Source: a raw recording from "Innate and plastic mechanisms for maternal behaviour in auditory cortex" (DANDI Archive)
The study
Isolated mouse pups emit ultrasonic distress calls, and virgin females can learn to retrieve pups while co-housed with a mother and litter. The authors imaged calcium in excitatory or inhibitory auditory cortex neurons of female mice during tones, pup calls and calls made faster or slower, to ask how much of the cortex's sensitivity to calls is innate and how experience and oxytocin shape it.

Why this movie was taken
It samples a pup-experienced (co-housed) virgin female, C57BL/6 mouse EV52, left auditory cortex in vivo, during pup calls morphed in tempo (changed interval between syllables). The session name includes 71b, listed as a prototypical call; its other numbers are unexplained. Single grey panel: two-photon imaging of a calcium indicator (type not recorded) in excitatory neurons; cells brighten as calcium rises with firing. Raw frames 288-521 of 1620 at 3.9 per second; 232 frames, 0-59.14 s. Three-frame running mean (0.8 s) and slight smoothing blur fast events. Fixed contrast, gamma 0.7; no motion or bleaching correction. Sound times are not stored; scale, depth and orientation are unknown.

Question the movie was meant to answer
Which excitatory neurons, if any, change calcium while tempo-morphed pup calls are played, and how do cells differ in timing and strength?

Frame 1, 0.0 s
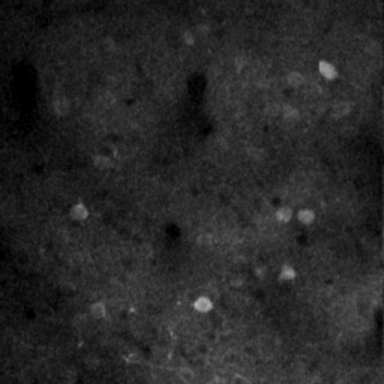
Excitatory neurons in this mouse's left auditory cortex are sitting in a sparse, mostly dim state, with a handful of somata standing out from a faint mesh of dendrites and axons (neuropil). When such a neuron fires, voltage-gated channels admit calcium, the indicator binds it and the soma brightens within a fraction of a second, then fades over about a second or more as pumps clear the ion. Auditory input arrives mainly from thalamus, while local inhibition normally keeps responses brief and restricted to few cells. The experiment asks which neurons follow pup calls when the interval between syllables is altered; cohabiting with a mother and litter may have broadened or sharpened that tuning.

About six or seven somata are bright, including two close neighbours, and several others are barely above the neuropil. The brightest look filled, without a dark nucleus, which probably reflects heavy indicator expression or indicator in the nucleus, so a single frame cannot separate this from ongoing firing. Thin bright processes run through one edge of the field, and the larger dark gaps are probably blood vessels or their shadows; the small round ones may be capillaries or unlabelled cells. Only changes from this baseline will reveal activity.

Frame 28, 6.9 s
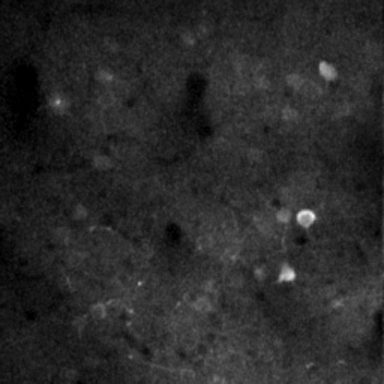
Individual excitatory neurons are firing at different times, with no field-wide volley. The soma below the central vessel shadow fades almost to neuropil level over about 5 s, and the one on the far left dims within 1-2 s. Both were therefore clearing calcium from earlier firing, so the first note's suggestion of heavy expression does not explain their brightness. It still fits the steady bright cell near the upper edge.

A pyramidal-shaped neuron fires repeatedly: its calcium peaks near 1.3 s, sags, peaks again near 4.4 s, dips at 6.1 s and is climbing a third time at 6.9 s. A thin process, probably its apical dendrite, lights with it, as expected if action potentials travel back into the dendrite and open calcium channels there. One of the paired neighbours bursts twice with similar strength. Its signal about doubles by 1.5 s, clears over some 4 s, then flares again by 6.9 s, its cytoplasm ringing a dimmer nucleus; its partner barely changes. So adjacent cells respond independently, probably through different inputs. Without sound times, calls and spontaneous firing remain indistinguishable.

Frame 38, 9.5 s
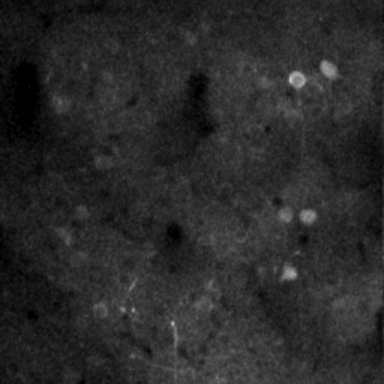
Activity passes from one set of excitatory neurons to another while most of the population stays quiet. The paired neighbour that flared at 6.9 s drops steeply by 8.2 s, then fades slowly, as expected when its burst ends and pumps and buffers clear calcium; its partner stays dim. The pyramidal neuron and its presumed apical dendrite are brightest together near 7.4 s, then both decline, which supports dendritic calcium entry linked to somatic spiking.

Beside the steady bright cell, a previously faint neuron flares between 9.0 and 9.5 s. Its cytoplasm forms a bright ring around a dimmer nucleus, and a faint process below it appears too, so it has probably just fired a short burst. Its steady neighbour does not follow. This staggered timing could reflect different call preferences or spontaneous firing.

Thin processes far from these somata also light up by 9.5 s. They may be active dendrites or axons, but a slight tissue shift could have brought them into focus.

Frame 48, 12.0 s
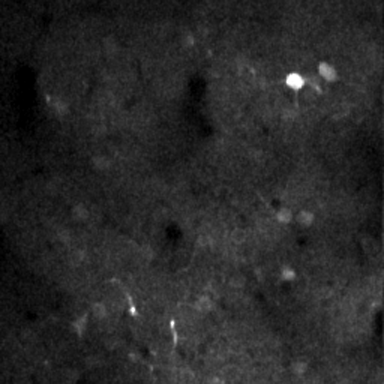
The neuron beside the steady cell is firing far more strongly than a short burst, correcting my last note. Its soma jumps from a ring at 9.5 s to near the display ceiling by 10.0 s and stays there through 12.0 s. It does so in two steps, sagging slightly near 10.8 s and rising again to 11.5 s, and the process below it dims and relights with the same timing, so spiking probably resumed, although a small tissue shift falls in the dip. Processes leaving the soma light with it, consistent with spikes invading its dendrites. Its dim nuclear centre disappears by 11.3 s, through calcium reaching nuclear indicator, cytoplasmic glare or a focus change. The adjacent steady cell still does not join.

A neuron near the lower edge also fires: its soma rises more than twofold between 10.0 and 11.3 s, about a second behind the burster's onset, then begins to clear. The paired neighbour that flared earlier has decayed to its partner's level, and the pyramidal neuron keeps dimming, so both have probably stopped bursting.

The distant thin processes fade by 10.8 s, then two segments relight together from 11.5 s. Shared input or one parent neuron could explain this, but the tissue shifts slightly and a faint triangular soma nearby comes and goes, so focus drift remains plausible.

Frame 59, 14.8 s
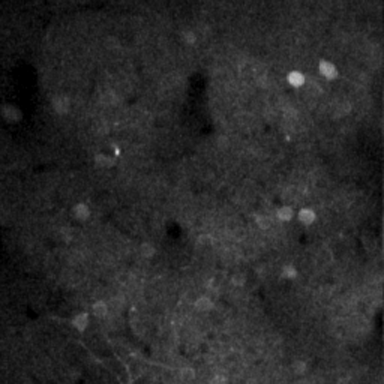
Firing passes to other excitatory neurons while the strong burster shuts down. That burster has probably slowed its spiking: its soma falls from near the display ceiling but is still bright at 14.8 s. The process below it is almost gone by 12.5 s, as expected if thin dendrites, with more membrane per volume, clear calcium faster than the soma.

The isolated neuron on the left, which was only clearing calcium at the start, now fires: it brightens by 12.5 s, peaks with short processes near 13.1 s, then fades over about 1.5 s, fitting a brief burst. A short process across the field follows almost the same time course without a visible soma; shared sound-driven input could explain this, but so could coincidence. One of the paired neighbours flares by 14.3 s and a faint triangular neuron on the other side of its partner rises with it, while the partner between them barely changes. Input can therefore reach two cells and skip the one they flank.

The two distant segments decay smoothly by about 14 s, favouring calcium signals over focus drift for them. The triangular soma and long thin processes farther left become clearer as the tissue shifts, so focus may contribute there.

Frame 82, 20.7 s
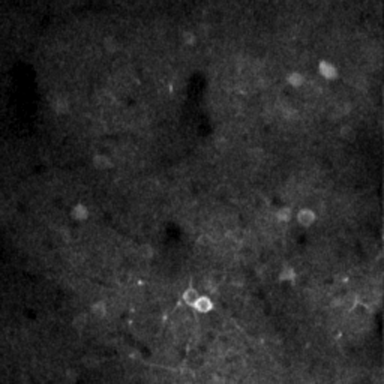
Several excitatory neurons now become active within about a second, after a stretch of mostly single-cell firing. Two touching neurons, one faint and the other scarcely visible at 19.7 s, are bright cytoplasmic rings by 20.7 s. Fine processes leave them and light with them, probably dendrites invaded by spikes. The paired neighbour that flared at 14.3 s had faded by 17.9 s and now rises again, while its partner barely changes. A distant branched process and scattered puncta also brighten. Shared sound-driven input or a local spontaneous event could recruit this subset; most neurons do not join. Adjacent cells can therefore be coactive, so their independence is not a general rule here.

Earlier, two separate process segments peak together near 16.6 s and largely fade by 18.7 s. One lies against the touching neurons, whose somata stay quiet then, and the other had lit at 12 s with a different segment. A fixed single parent for such groups is therefore less likely than common input. The isolated neuron on the left fires again, more strongly than at 13.1 s, peaking at 17.7 s and decaying over 2-3 s. The strong burster rises slightly near 15.9 s, probably from a few more spikes, then clears calcium for several seconds.

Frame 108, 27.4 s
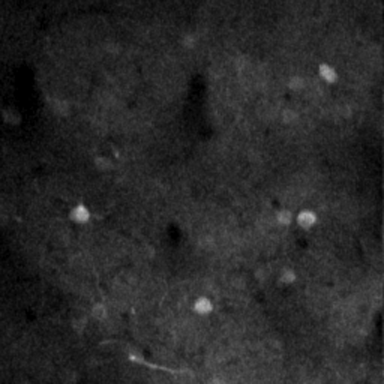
The joint activation at 20.7 s splits into different firing patterns, as expected if the touching neurons share only some input. One fades almost to neuropil over 1-2 s, through a brief response or a slight focus change. Its partner keeps rising to 21.5 s, dips at 23.0 s, flares to near the display ceiling at 23.8-24.1 s, and rises a third time at 26.4 s, so it probably fired at least three bursts. It then dims by 27.4 s. Its ring becomes a filled disc, which could mean calcium lingering in the nucleus, though tissue shift may contribute.

The active paired neighbour peaks at 21.2 s, flares at 24.1 s and rises again by 27.4 s, about 3 s apart. Repeated sounds could drive this, but so could spontaneous bursting. The isolated neuron on the left follows its own course, brightening with short dendrites only by 25.1 s, fading, then rising again at 27.4 s. A beaded process far from these somata lights at 27.4 s from a compact bright spot at one end, so its parent neuron probably lies partly out of plane. Three separate cells thus rise together at 27.4 s, which favours some shared drive. The earlier strong burster has nearly cleared its calcium.

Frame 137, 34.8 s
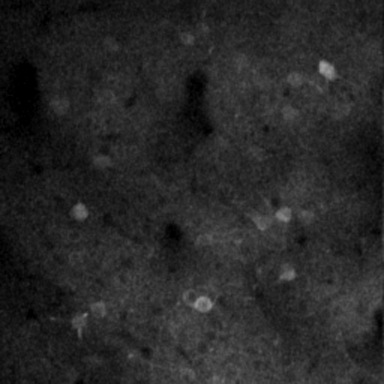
Excitatory neurons that burst earlier clear their calcium, then parts of the local group fire again. The isolated neuron on the left is the most active soma here: its rise peaks at 27.6 s, and after clearing it fires again to a second peak at 31.7 s. A neuron above it and a triangular neuron beside the quiet partner rise in the same second, near 31.2-31.5 s, so this is a small shared recruitment. The triangular neuron fades by 33.5 s and returns at 34.8 s, probably firing twice.

The touching neuron that looked like a filled disc declines through 33.5 s, then brightens at 34.8 s as a sharp ring, with its faint neighbour reappearing beside it. This repeats their pairing at 20.7 s and strengthens the case for some shared input. The dark nucleus of the renewed ring fits fresh calcium entry into cytoplasm, though focus may contribute.

The active paired neighbour fades almost to neuropil without flaring again, so its roughly 3 s repetition does not continue. A sound may have changed to a tempo it does not prefer, or its bursts may have been spontaneous. Its quieter partner rises modestly. Different thin processes light in turn between 28.7 and 32.3 s, mostly without a visible parent soma.

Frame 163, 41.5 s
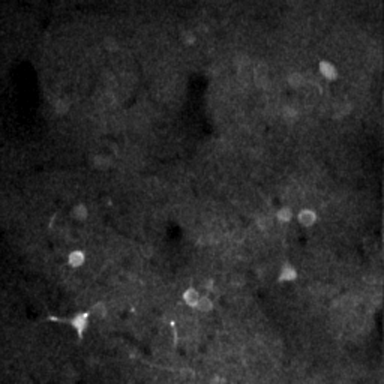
Several excitatory neurons again become active within about a second and a half, with a membership that only partly overlaps that of 20.7 s. The fainter touching neuron leads from 39.7 s. Between 40.7 and 41.5 s a scarcely visible neuron on the left becomes a bright ring, a multipolar-looking neuron lights along with three dendrite stumps, and the active paired neighbour flares again while its partner stays level. Such scattered recruitment could come from sound-driven input or a spontaneous local event; most neurons still do not join.

The touching neurons are active together around 36 s but not in step: the brighter one peaks near 35.1 s and the fainter one over a second later, and both fade by 37.1-37.4 s. At 40.5 s only the previously fainter one flares strongly, with a process above it, so their input is at most partly shared and the dominant cell can switch.

The pyramidal neuron and the isolated neuron on the left both peak near 36.6-36.9 s; the left one then clears calcium over about 4 s. A branched process lights at 38.1 s and is gone by 39.2 s, but its bright node fades more slowly, probably because this thicker or cross-cut segment clears calcium later.

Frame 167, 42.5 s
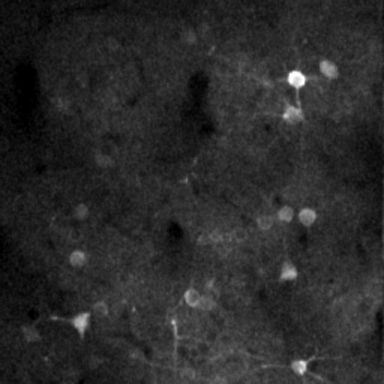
The strong burster from 9-12 s fires hard again, while neurons recruited at 40.5-41.5 s begin clearing calcium. Beside the steady cell, which again does not join, its faint soma becomes a ring by 41.7 s and nears the display ceiling by 42.5 s. The process below it becomes visible farther from the soma over about half a second, and fine side branches follow, consistent with spikes invading its dendrites. Spikes cross a dendrite in milliseconds, so this slow spread reflects calcium accumulating to visible levels in thinner segments, not the wave of excitation itself. The same cell bursting about 32 s later could mean it prefers a repeated call, or that it is prone to spontaneous bursts.

A neuron just below brightens about half a second later, and the lower-edge neuron that fired at 11 s, now multipolar-looking, lights with its dendrites from 42.0 s. It again follows the burster's onset by under a second. This stagger does not show that the burster drives them; shared input is as likely, and averaging blurs onsets.

The left ring cell dims to a filled disc and the earlier multipolar neuron fades, probably as firing stops. The active paired neighbour peaks near 42.0 s, then declines.

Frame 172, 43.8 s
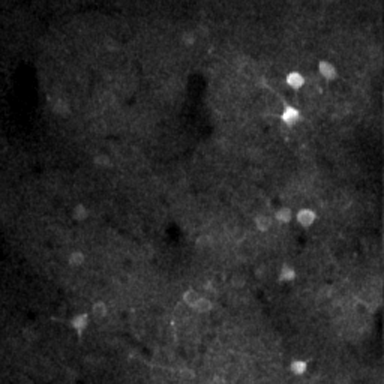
The neuron just below the burster now becomes the strongest new responder: its soma climbs from moderate at 42.5 s to near the display ceiling by 43.0 s and is still bright at 43.8 s, probably from a burst of spikes. The base of one dendrite is bright before the soma fills, and several dendrites, including a long oblique one, stand out by 42.8-43.0 s. Thin processes have little volume to fill or clear, which fits their early rise and their fading by 43.8 s while the soma stays bright.

The process linking the two cells weakens as the lower neuron brightens, supporting its assignment to the burster, whose soma dims only slightly. The distant multipolar neuron likewise loses its dendritic signal before its soma.

Most cells recruited at 40.5-41.5 s keep clearing calcium. One paired neighbour rises modestly as a ring at 43.8 s while its partner dims, so the pair still behaves independently.

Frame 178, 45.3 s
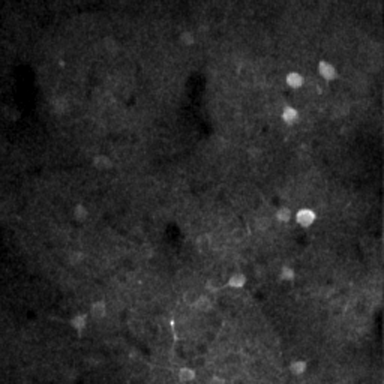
The two strongest responders now clear calcium while other excitatory neurons take over. The burster and the neuron below it both fall steadily from near the display ceiling to a moderate level by 45.3 s, and the lower cell loses its remaining dendrites first. Their steady neighbour holds its level, so the decline reflects their own activity rather than a general loss of signal.

Just below them, a faint neuron appears as a ring with a thin process at 44.0-44.5 s and fades within a second, fitting a few spikes. The paired neighbour that was already a ring jumps again at 45.3 s, probably a renewed burst, without its partner.

Near the fading touching neurons, a scarcely visible neuron lights between 45.1 and 45.3 s with a process on one side. A beaded process lights from 44.5 s and stays bright; a soma beyond its lower end follows at 45.3 s, but the delay makes a link uncertain. The near-simultaneous somatic onsets could reflect a sound or spontaneous shared input.

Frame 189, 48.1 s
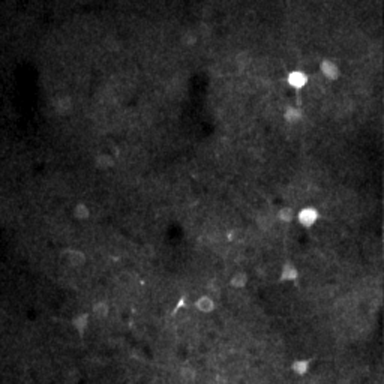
Several scattered excitatory neurons fire together again after about a second of clearing calcium. The strong burster, still fading at 47.1 s, becomes a ring with its lower process at 47.6 s and reaches the display ceiling by 48.1 s, about 6 s after its last burst began. The active paired neighbour falls through 47.4 s, then flares with it. Over the same half second the pyramidal neuron rises modestly, the brighter of the two touching neurons reappears as a ring, and a branched process beside it lights. Its touching partner, dominant at 40.5 s, stays dim, so the lead has switched back. The lower-edge neuron that followed the burster at 42 s now leads slightly, lighting with its dendrites by 47.1 s, so their order is not fixed. This clustering, the densest of the movie so far, favours shared drive, by sound or spontaneous cortical activity.

The neuron below the burster keeps dimming, so their sequence at 42.5 s was not a fixed one; neither the steady cell nor the quiet partner joins.

At 45.8 s a process curves from the recently activated soma towards the beaded one, and all fade by 46.3 s, so that soma is now the likelier parent.

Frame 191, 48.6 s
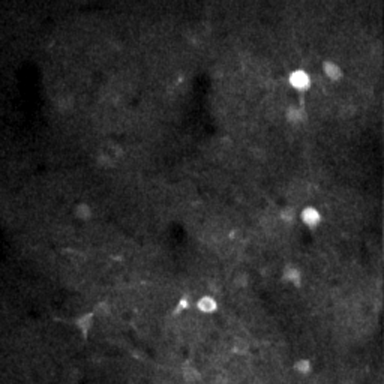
The cluster that fired together at 48.1 s now separates: one excitatory neuron keeps building calcium while others level off or clear it. The ring cell beside the branched process, the brighter of the touching neurons, more than doubles its signal between 48.1 and 48.6 s, so spiking probably continued after the shared onset. A gradual tissue drift begins over the same half second, but the quiet partner of the paired neighbours changes little, so the drift does not explain a rise this large. The ring cell's cytoplasm brightens before its nucleus fills in, as expected when calcium enters across the plasma membrane. The neighbouring process loses its fine tip while its thicker node stays bright, consistent with faster clearance in thin dendrites.

The strong burster stays near the display ceiling, where further rises would be hidden, and the active paired neighbour only begins to dim. The early-firing neuron at the lower edge fades and loses its process, fitting a shorter burst. A triangular neuron on the left, the multipolar cell of 41.5 s, and thin processes nearby appear more clearly by 48.6 s, but the drift could have helped bring them into focus.

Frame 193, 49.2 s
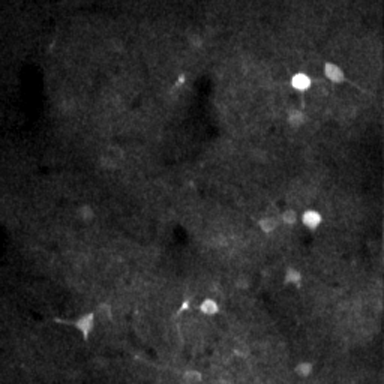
The ring cell that kept building calcium has now peaked and begins to clear it, while the burster stays near the display ceiling, where continued spiking and slow clearance look alike. The ring cell peaks at 48.9 s, then its rim dims and the rim-to-nucleus contrast shrinks by 49.2 s, as expected if calcium entry stops while nuclear calcium lingers. The process below the burster weakens ahead of its soma, again fitting faster dendritic clearance.

On the far side of the quiet partner, the triangular neuron that flanks it appears with a short process at 49.2 s, its signal up by about half within one frame step, probably from renewed spikes. The steady cell beside the burster also begins to rise, by about a quarter since 48.6 s, and gains a thin process. The tissue is still drifting and the partner sharpens into a ring, so focus may sharpen edges, but the partner changes by less than a tenth, which makes focus alone an unlikely cause for the other two.

The triangular neuron on the left brightens with its process through both steps, nearly doubling while the drift slows, so calcium entry probably dominates there.

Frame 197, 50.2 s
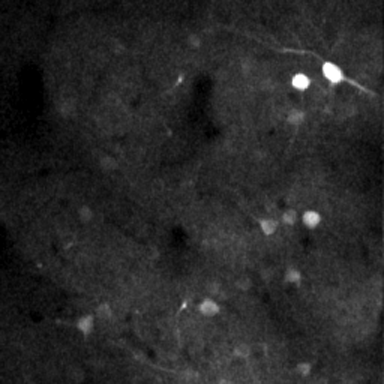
The "steady" cell beside the burster now fires strongly, so its constant brightness does not mean it is damaged or unable to respond. Heavy baseline indicator still fits its filled look; in somatosensory cortex, neurons with indicator-filled nuclei tend to respond less (PMC9699699), but this one can still burst. Calcium climbs on top of its baseline from about 49.2 s to near the display ceiling by 50.2 s. A process at each end of the soma lights as it climbs, the longer one traceable far across the field by 50.2 s, as expected if spikes invade the dendrites. The rise over about a second suggests several spikes, though averaging smooths it.

The triangular neuron beyond the quiet partner peaks with its process near 49.7 s and is already clearing by 50.2 s, a brief response. The partner changes only slightly.

The burster's soma stays near the ceiling as its lower process fades, while the active paired neighbour, the ring cell and the left triangular neuron clear calcium. The steady cell's lag of about 1.5 s behind the 48.1 s group could reflect a later sound, different tempo preference or spontaneous firing.

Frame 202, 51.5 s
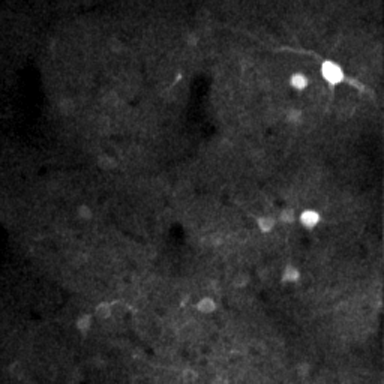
The active paired neighbour fires again while the formerly steady cell stays near the display ceiling. The neighbour's soma rises from 50.7 s to near the ceiling by 51.5 s, and its quiet partner still does not join. Its rises beginning near 45, 47.6 and now 50.7 s are roughly 3 s apart, like those between 21 and 27 s, but another rise beginning near 43.8 s came only about 1.3 s before the first, so the spacing is not strict. Regularly spaced sounds could drive it, but so could spontaneous bursting. The neuron beyond the partner fades by 50.9 s and brightens again at 51.5 s together with the pyramidal neuron below, probably through renewed spikes, so three cells share this rise.

The formerly steady cell's long process slowly loses its far end while the soma stays saturated, as expected if thin dendrites clear calcium first. The burster finally dims slightly, so clearance now outpaces entry.

On the left, a faint ring neuron gains a curved process by 51.5 s. Its soma changes no more than it does at rest, so the process may belong to another neuron or have drifted into focus.

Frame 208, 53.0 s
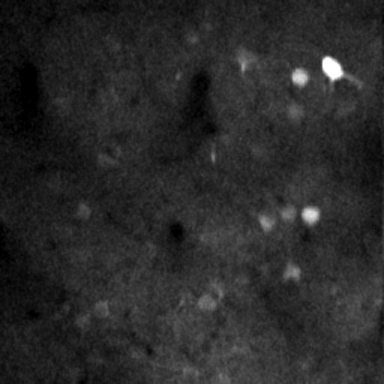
Calcium clearance now dominates among the neurons that fired at 50-51.5 s, while a few others take over. The formerly steady cell's soma stays near the display ceiling, but its long process shortens steadily and is almost gone by 53.0 s, and the opposite one thins. Its thin dendrites are clearing calcium even though the saturated soma hides any decline. The active paired neighbour dims slowly without a new flare, and the burster beside the steady cell also fades.

The neuron beyond the quiet partner holds its signal with its process until about 52.2 s, then both weaken, so its renewed firing was probably brief. A branched process beside the ring cell lights near 52.0-52.2 s and fades within a second, while the ring cell itself dims, so another neuron may own it.

A scarcely visible neuron on the burster's other side appears by 52.5 s with a brighter process. It has probably fired, although the tissue drifts gradually, so focus could contribute.

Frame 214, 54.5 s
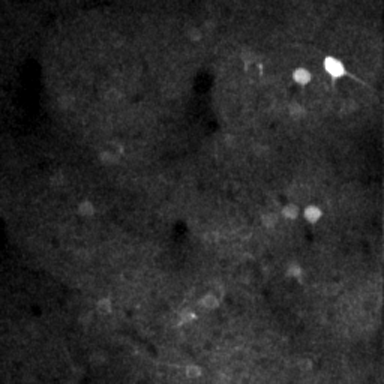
A few scattered excitatory neurons give small, brief responses while the earlier strong responders keep clearing calcium. Near the cluster containing the ring cell, a short branched process lights from 53.5 s, is brightest around 54.0 s and starts to fade by 54.5 s, while the soma above it does not rise. That fits a local dendritic signal, or spikes in a neuron lying partly out of plane. On the left, a scarcely visible neuron and its thin process appear at 53.8-54.0 s and are nearly gone by 54.5 s, probably after a few spikes. A lower-edge neuron, not the one that fired with the burster, becomes a clearer ring over the same second. The near coincidence could reflect weak shared drive, by sound or spontaneous activity.

The active paired neighbour dims without the flare a 3 s spacing would predict, and the neuron beyond its partner fades almost to neuropil.

The formerly steady cell's long process does not return, which supports dendritic clearance. Its opposite, shorter process looks thinner, sharper and longer again by 54.5 s without a visible new burst, so focus drift probably contributed to the thinning of that one.

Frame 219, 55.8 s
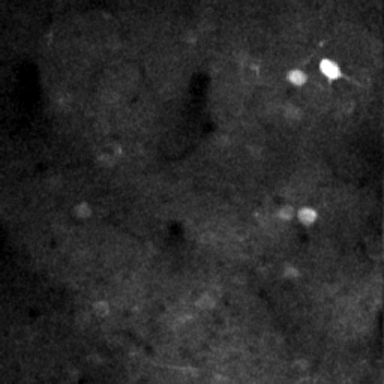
Calcium clearance dominates as the last small responses end, and no new group of excitatory neurons is recruited. The short branched process near the ring cell loses its bright node steadily from 54.8 s and is almost at neuropil level by 55.8 s. The soma above it also fades, so neither shows renewed firing. The neuron beyond the quiet partner disappears apart from a small nearby punctum, and the lower-edge ring neuron fades too. However, the tissue shifts and the vessel shadow changes shape, so focus loss probably adds to these declines.

One thin process between the burster and the formerly steady cell appears by 55.3 s and gains a bright node that persists. Neither soma visibly rises, so this may be a dendrite or axon of an out-of-plane neuron, or simply one brought into focus.

The active paired neighbour turns from clearing to rising at 55.8 s, gaining nearly a fifth in one frame step. The tissue shifts then too, but its quiet partner, a soma's width away, keeps its level, so renewed firing is the likelier reading than focus.

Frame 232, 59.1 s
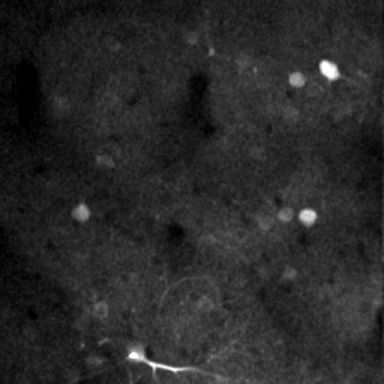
A neuron at the lower edge ends the recording with one of its strongest responses. Its thick dendrite, the process that lit more weakly at 27.4 s and still faintly visible at 55.8 s, brightens by 58.1 s and nears the display ceiling by 58.6-59.1 s, with fine branches. Because the dendrite was already in plane, calcium entry explains this better than focus. Its soma shows only as a compact bright spot with a blurred glow, so it probably lies partly out of plane. A thin curved process lights nearby by 58.6 s, but its parent is unclear.

About a second earlier, the isolated neuron on the left jumps at 57.3 s with three short dendrites, after some 20 s without a strong burst; these fade by 58.1 s while its soma clears more slowly, again fitting faster dendritic clearance. The active paired neighbour bursts twice more, peaking at 56.3 and 58.4 s and clearing calcium in between, with its quiet partner level throughout. The triangular neuron beyond that partner briefly reappears with the second burst.

Overall, this minute shows sparse, staggered firing with occasional shared recruitment; without sound times, tempo preference remains untested.

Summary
Excitatory neurons in this auditory cortex fire sparsely and in turn. Spikes open calcium channels, calcium binds the indicator, and pumps clear it over seconds, usually faster in thin dendrites than in somata. From 0 to 7 s, some cells clear earlier calcium while a pyramidal neuron and one of two paired neighbours burst repeatedly. One neuron bursts strongly at 9-12 s, and a lower-edge multipolar neuron follows it. An isolated neuron on the left fires at 13.1 and 17.7 s. Two touching neurons activate together at 20.7 s, then diverge. Scattered cells light within about 1.5 s around 41 s, the burster returns at 42.5 s, and the neuron below it peaks near 43.3 s. The largest shared event comes at 48.1 s and recruits more cells than independent firing would be expected to. A cell bright since the start, with little change until then, fires at 49.2-50.2 s and lights a long process. Clearance then dominates, apart from further bursts of the paired neighbour and left neuron, until another lower-edge neuron lights its thick dendrite at 58.1-59.1 s. Most neurons stay quiet, probably because local inhibition and selective input limit recruitment, though the movie does not test this. Tissue shifts, largest after 48 s, make some faint changes uncertain.

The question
The movie answers this partly. It shows which neurons change calcium: the burster (10.0-12.0, 42.5 and 48.1 s), the neuron below it (43.3 s), the multipolar lower-edge neuron (11.3, 43.0, 47.6 s), the left neuron (seven peaks between 13.1 and 57.6 s), the pyramidal neuron (mainly 1.3-7.4 and 36.6-51.7 s), the touching pair (20.7, about 36 s, then one cell at 24.1 and 48.9 s and the other at 41.7 s), one of the paired neighbours (more than a dozen rises while its partner barely changes), the formerly steady cell (50.2 s) and the thick-dendrite neuron (27.6 and 59.1 s). Strength ranges from faint rings to saturated somata, and timing from changes lasting about a second to signals lasting many seconds. It does not show which changes follow calls, because sound times are missing. Across cells, onsets cluster at about 3.4 s spacing somewhat more than chance predicts, and another recording of this field clusters near 6.5 s. Regular sounds, a cortical rhythm or movement could each cause this. Tempo preference, and any effect of co-housing, therefore cannot be judged.

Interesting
1. The touching neurons rise together (20.7 s, and a second apart near 36 s), yet the dominant one switches by 40.5 s and back by 48.6 s. In other recordings of this field each can also fire strongly with little from the other. They may share only some input. The switch is clear, the cause a guess. Paired recordings during repeated calls could separate shared input from direct coupling or optical crosstalk.

2. The formerly steady cell looks filled from the start, and its soma is still at the display ceiling at 59.1 s, so its decay cannot be fitted here. In another recording of the same field its signal fell with a time constant of about 10 s, against 3-4 s in the two active cells beside it. Heavy indicator expression may buffer calcium and slow its clearance, or spiking may continue. I am fairly confident of the slow decay, less of the cause. Cell-attached recording with imaging below saturation, plus a nuclear marker, would test this.

3. The thick-dendrite neuron gives a modest response at 27.6 s and a much stronger one at 59.1 s. This could be back-propagating spikes or a dendritic calcium spike. The calcium rise is likely; its origin is open, because the soma lies partly out of plane. Fast multi-plane imaging of soma and dendrite could show which leads.

